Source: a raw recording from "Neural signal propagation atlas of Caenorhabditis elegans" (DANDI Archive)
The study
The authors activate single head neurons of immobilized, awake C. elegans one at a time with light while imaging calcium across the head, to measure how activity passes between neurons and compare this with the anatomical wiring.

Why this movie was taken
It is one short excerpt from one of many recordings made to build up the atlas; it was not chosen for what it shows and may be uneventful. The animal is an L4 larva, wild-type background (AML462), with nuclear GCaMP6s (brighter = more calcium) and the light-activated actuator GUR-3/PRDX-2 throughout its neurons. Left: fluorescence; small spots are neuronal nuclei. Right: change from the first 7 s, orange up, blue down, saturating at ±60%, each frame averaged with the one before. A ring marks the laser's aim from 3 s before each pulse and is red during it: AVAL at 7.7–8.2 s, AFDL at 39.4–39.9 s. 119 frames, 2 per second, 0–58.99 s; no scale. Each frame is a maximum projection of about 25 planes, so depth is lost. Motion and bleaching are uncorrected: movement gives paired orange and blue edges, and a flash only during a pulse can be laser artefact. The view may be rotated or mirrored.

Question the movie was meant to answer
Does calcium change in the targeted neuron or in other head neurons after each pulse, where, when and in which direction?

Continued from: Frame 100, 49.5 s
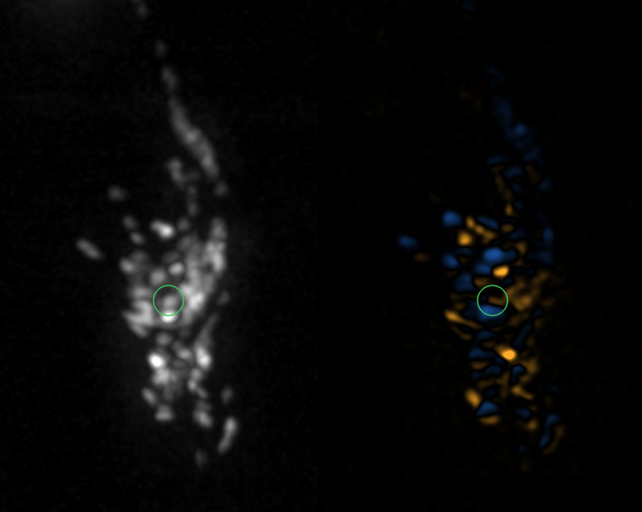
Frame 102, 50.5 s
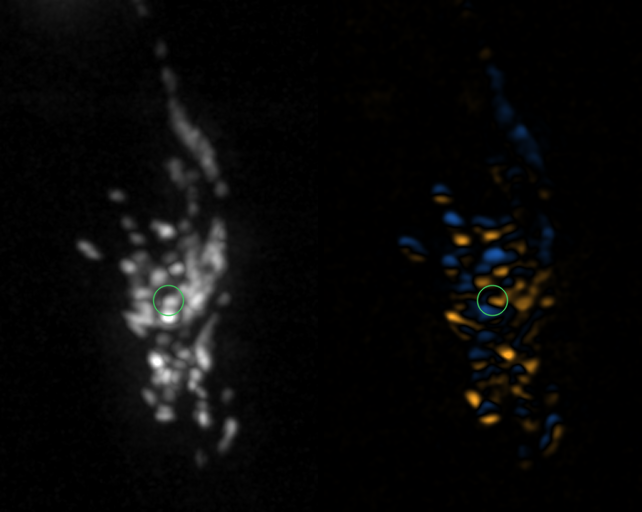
The head slides slightly backward, while the modest rises around AFDL's aim persist. Outlying nuclei on the opposite flank from the adjoining cluster shift tailward, each gaining a dip on its anterior edge and a rise on its posterior edge that is clearer at 50.5 s than at 49.5 s. In the same second the strip in the target area regains strength and its fluorescence brightens, while the well-anterior nucleus re-forms a compact rise from its fragments. Shared displacement explains these quick changes better than a second wave of AFDL activity 11 s after its pulse. It does not explain why the target area has been raised on average since about 44 s, so a modest lasting calcium rise in AFDL or a neighbour is still possible.

The cluster beside the target persists at about 20–25% above its early level but breaks into patches, so position shapes it too.

The neighbour of the early anterior candidate and the small nucleus posterior to AVAL weaken briefly in the change signal, repeating the earlier opposition. An outer posterior nucleus stays strongly raised, having climbed since long before this pulse, and nothing new appears to spread from AFDL.

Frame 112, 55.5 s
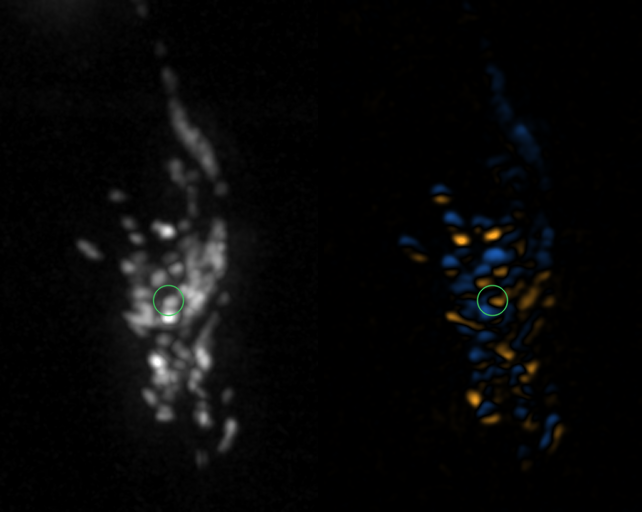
The head rocks forward and back again, and the target area stays modestly raised 16 s after AFDL's pulse. Outlying nuclei lose most of their paired edges by 51.5–52 s and regain them from 53 s, so the backward slide was part of a reversible movement. The strip persists through both phases at about 20–50% above its early level, which fits modest sustained calcium in AFDL or an overlapping cell, though a dip beside it still allows displacement.

The cluster beside the target becomes narrower and weaker, falling from about 20% to 10% above its early level. Its steady decline since 43 s looks like slow calcium clearance, since the head as a whole has hardly bleached.

The small nucleus posterior to AVAL reaches about twice its early brightness near 52 s, stays strong until 54.5 s and then drops by 55.5 s. The drop coincides with fading of nearby posterior signals and with brightening of the well-anterior nucleus, so movement shapes it, but the climb over 10 s suggests calcium too. It also rose slowly after AVAL's pulse, so shared delayed input or spontaneous activity could be involved. No wider spread from AFDL is evident.

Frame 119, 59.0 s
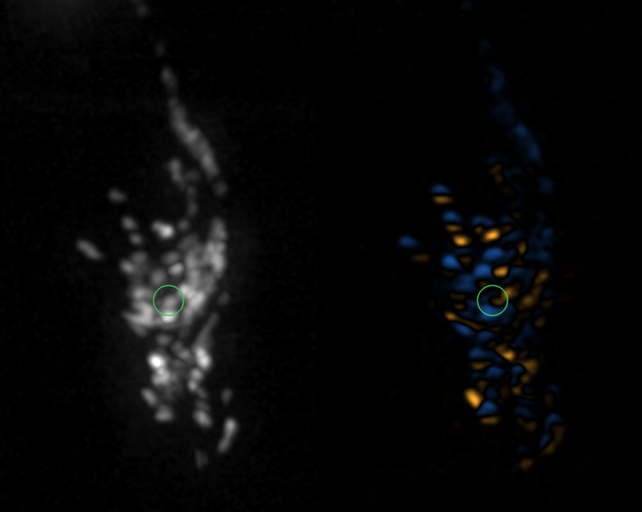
The response beside AFDL's aim has run its course by the end of the movie, almost 20 s after the pulse. The cluster is back to within about 5–10% of its early level from 56 s, completing a decay of roughly 15 s. The strip in the target area is still raised until about 58 s, strongest near 57 s, and shrinks to a faint rim by 59 s as the fluorescence there dims. Part of that last change is movement, because the well-anterior nucleus dips, recovers and weakens again in these seconds and outlying nuclei keep their paired edges. Whether AFDL itself held extra calcium therefore stays uncertain.

AVAL ends about a quarter below its early level and shows no late activation. Its decline is not general bleaching, so falling calcium or a slow change of depth is likelier.

An outer nucleus of the posterior group remains strongly raised, by about 85%, through these shifts. It has climbed gradually since about 19 s, well before AFDL was stimulated, so slow spontaneous calcium is plausible and AFDL cannot have started it. Weak evoked responses elsewhere could still be hidden by movement and overlapping cells.

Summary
Light acting through GUR-3/PRDX-2 should depolarize a targeted neuron, open its calcium channels and let activity pass on through synapses, gap junctions or neuropeptides. Nuclear GCaMP6s reports the calcium with some lag. The head was near rest at first, with AVAL among the brightest nuclei. At its pulse (7.7–8.2 s) AVAL brightened within one frame; most of that went within a second, but AVAL then averaged about 15% above its early level until about 34 s, before falling to or below it by 35 s. A patch just beside AVAL rose with the pulse and grew to a compact spot 60–70% up at 15–23 s, fading over the next ten seconds. AFDL's pulse (39.4–39.9 s) gave a local flash, and the cluster beside the aim stepped up to about 40% by 40 s, then decayed smoothly over about 15 s. The target area itself rose slowly from about 43 s and stayed modestly, unsteadily raised. Over all this, many nuclei flickered together within a second or so, probably because of small depth shifts of the head.

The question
Yes, calcium probably changed after each pulse, mainly right beside the target. After AVAL's pulse the adjacent patch rose within half a second and stayed up; AVAL itself showed a flash and then a modest plateau, which movement may partly explain. After AFDL's pulse the adjacent cluster rose within a second and outlasted the light by many seconds; the targeted spot showed mostly a flash, then a weak delayed rise. These two adjacent rises are the most abrupt sustained increases in the movie, and both coincide with pulses. They cannot be assigned to named cells, and direct light, transmission from the target or a misplaced target nucleus could each explain them. A nucleus just anterior to AVAL was also raised from 8 to about 19 s, less securely. Dips occurred, but none is clearly evoked inhibition, and spread across the head is not demonstrated.

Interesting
1. The rises beside AVAL and beside AFDL lie at a similar distance on the same side of each aim. Light reaching neighbours directly would do this, as would shared input to that group. Confidence is fairly high that calcium rose, low as to cause. Repeated pulses with the aim offset, and synaptic- or peptide-release mutants, would separate these.

2. One small nucleus posterior to AVAL rose slowly after both pulses, peaking near 17 s and 52 s. It could receive delayed input from both targets or be spontaneously active; two pulses cannot decide. A different, outer posterior nucleus climbed steadily from about 19 s to the end, so AFDL did not start it. Cell identification and recordings without stimulation would test both.

3. AVAL and the well-anterior nucleus flicker together while others do the opposite. Depth movement, perhaps pharyngeal, is likely; opposed circuit activity is less likely. A calcium-insensitive nuclear marker, tracked in three dimensions at faster sampling, would distinguish them.

